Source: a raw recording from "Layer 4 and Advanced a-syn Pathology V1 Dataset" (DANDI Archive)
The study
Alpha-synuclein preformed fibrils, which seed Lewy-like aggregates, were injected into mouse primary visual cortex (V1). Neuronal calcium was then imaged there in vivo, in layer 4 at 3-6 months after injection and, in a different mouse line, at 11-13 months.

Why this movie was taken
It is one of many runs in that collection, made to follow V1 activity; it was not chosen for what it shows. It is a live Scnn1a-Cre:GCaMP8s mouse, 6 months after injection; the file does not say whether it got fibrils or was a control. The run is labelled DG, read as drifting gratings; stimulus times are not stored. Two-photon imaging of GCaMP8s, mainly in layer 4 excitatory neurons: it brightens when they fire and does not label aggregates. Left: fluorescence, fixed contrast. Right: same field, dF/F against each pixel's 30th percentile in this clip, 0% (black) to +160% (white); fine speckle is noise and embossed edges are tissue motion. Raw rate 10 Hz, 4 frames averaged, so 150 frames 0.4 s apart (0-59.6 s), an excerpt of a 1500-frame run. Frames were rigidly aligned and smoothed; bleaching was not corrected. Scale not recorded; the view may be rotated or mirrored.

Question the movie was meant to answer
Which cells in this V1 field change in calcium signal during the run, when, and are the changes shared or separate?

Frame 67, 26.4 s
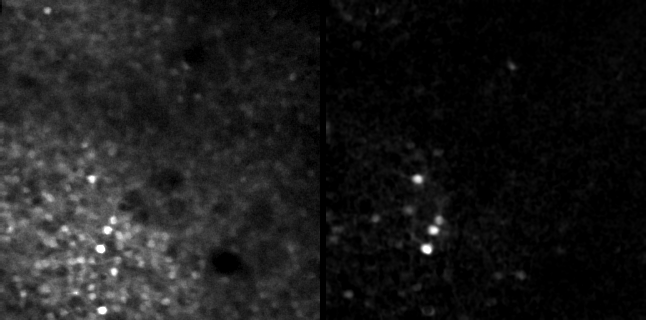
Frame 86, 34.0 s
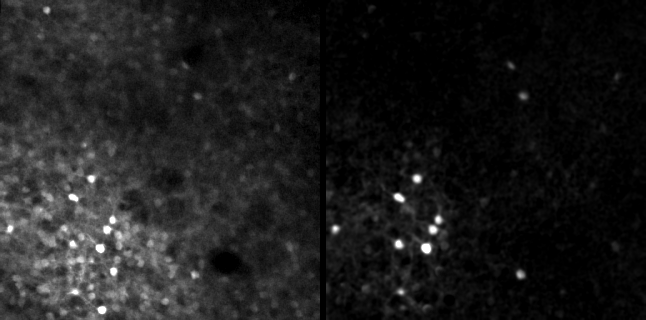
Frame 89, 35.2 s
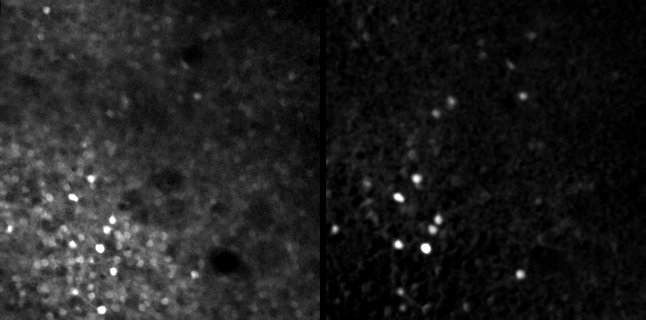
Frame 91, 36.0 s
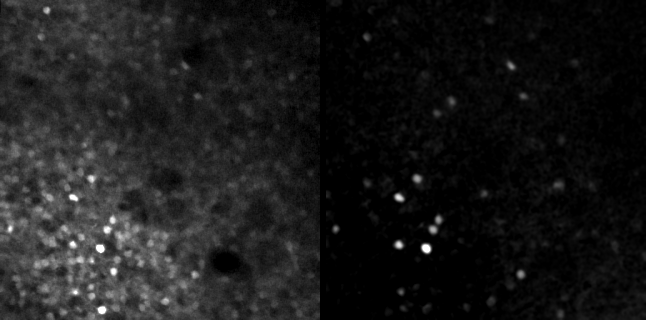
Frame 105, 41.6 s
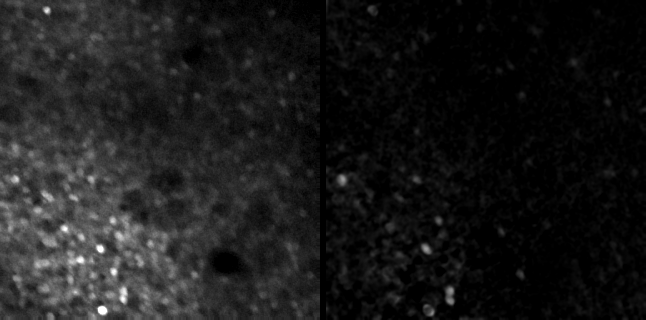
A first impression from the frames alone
One layer 4 neuron switches on in one step and stays near the dF/F ceiling for about 34 s. The frames show this soma near baseline at 25.6 s, bright at 26.0 to 26.4 s, then almost continuously at or near +160% to the end, while the two partners that switched on with it fade, revive and fade again. GCaMP8s decays in under a second, so a single burst cannot explain it. Inference: sustained firing, a long depolarised state, very strong stimulus preference, or slow calcium clearance in an unhealthy or indicator-overloaded cell. The plane had settled by about 24.4 s, before the onset, so focus alone is unlikely to explain it. The only clear dip (41.2 to 41.6 s) falls on the brief return of the earlier plane. Display saturation may hide repeated bursts.

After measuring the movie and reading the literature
A neuron stays bright; its steadiness is unmeasurable
One mouse visual-cortex neuron stepped up and stayed above its resting brightness for at least 34 seconds, but the display is saturated there, so the movie hints at rises and falls shared with its neighbours and cannot show whether the cell held a steady level.

Neurons in layer 4 of visual cortex usually answer gratings with brief bursts. Here one neuron steps up at 26 s and sits at the display ceiling to the end of the clip. Did it hold a steady high-calcium state?

What cannot be shown comes first. Most of its core pixels are saturated throughout. I initially read never-saturated pixels at the soma edge as a train of 12 bursts. A fairer test, with noise scaled from 13 steady bright cells, leaves 2 of 10 later jumps (32.4 and 38.0 s), both accompanied by a plane shift and a global rise, and nuisance signals explain 42% of the edge variance. Neither bursts nor a steady level is demonstrated.

The step itself is sound. The core goes from 1070 to at least 1456 raw units in one 0.4 s frame and stays at least 68% above rest in 84 of 84 later frames. The plane had not fully settled, contrary to the first reader, but focus alone fails: when the plane swung back at 41.6 s the core was 1417 or more, against 883 in matched earlier frames.

Some modulation beneath the ceiling is likely. The edge measure works in 8 of 8 other cells. In this cell it ranges from 0.27 of peak to peak, and after removal of motion, plane, sharpness and global brightness it still follows three neighbours (r 0.65, null limit 0.20). Seven of ten small later jumps coincide with a neighbour's; three do not. Shared visual or state-dependent drive is a reasonable inference, but stimulus times are missing and no period appears. Unlike its neighbours, this cell did not return to rest. Ongoing firing is the simplest reason; a true plateau or slow calcium clearance remains possible.

Could the processing have made it? Four-frame averaging and clipping can make bursts look continuous; the 30th-percentile baseline sets the apparent ceiling; the 60 s excerpt hides the end. Averaging and smoothing would not create the one-frame step, which is also in the fluorescence panel, and rigid alignment leaves under half a pixel of shift.

No other opened movie shows this field, so recurrence is untested. High runs of 10-28 s, some clipped or drifting, occur in the other five. No source paper was found. The nearest opened study reports larger, more frequent transients with normal decay after fibrils in another area. Nothing ties this one cell, of unknown treatment group, to synuclein. I score it low.

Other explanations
1. Steady firing or a depolarised/calcium plateau, little modulated: about 20%. For: clipped core flat, edge CV near that of steady bright cells. Against: residual covariation with neighbours, wide edge range (0.27 to 1 of peak).
2. Separate bursts with slow calcium clearance or indicator loading in this cell: about 15%. For: a 2-3 s fall after 26.4 s, against jGCaMP8s visual half-decay upper quartile 0.24, maximum 0.67, read as seconds. Against: P1-P3 also fall over seconds; tapering firing looks the same.
3. Focus shift as sole cause: below 3%, from the matched-plane test; it does contribute to edge fluctuations.
4. Fibril-linked hyperactivity: not testable; a cause, not a competing trace shape.

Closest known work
Nearest: PMC8643497 (opened, passages): GCaMP6s in S1 layer 2/3 nine months after intrastriatal fibrils; more frequent and larger transients, decay unchanged. Same: fibril model and single-cell calcium. Differs: area, indicator, known groups; no half-minute single-cell epochs in passages read. Left as new: only one undocumented example of a 34 s epoch, of unknown group.
PMC10060165 (opened, passages): jGCaMP8s in mouse V1 with gratings; 75th percentile response 183%, so exceeding this movie's ceiling is ordinary; no sustained epochs in passages read.
PMC6971207 (opened, passages): layer 4 Scnn1a V1 GCaMP6f grating responses over days; not single-cell states.
PMC11630621 (not opened, abstract opening): plateau potentials and persistent firing in prefrontal slices; a lead only.

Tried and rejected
Counting bursts with pre-onset noise (12 jumps): rejected, since only 2 of 10 later jumps pass noise from 13 steady bright cells. Soma core: saturated. Gaussian extrapolation of peak: assumed width 2.9 px against 2.5 fitted. Edge-ratio peak: median 4.4- or 5.4-fold by ring, outer ring unusable. Edge of control cell D: background subtraction left almost no signal, CV above 4, unusable. Stimulus period: none. This field in other runs: no match, where a true match gave 0.95. Ranking T as longest of all movies: rests on clipped traces (34 s against 8.4 s on unsaturated pixels).

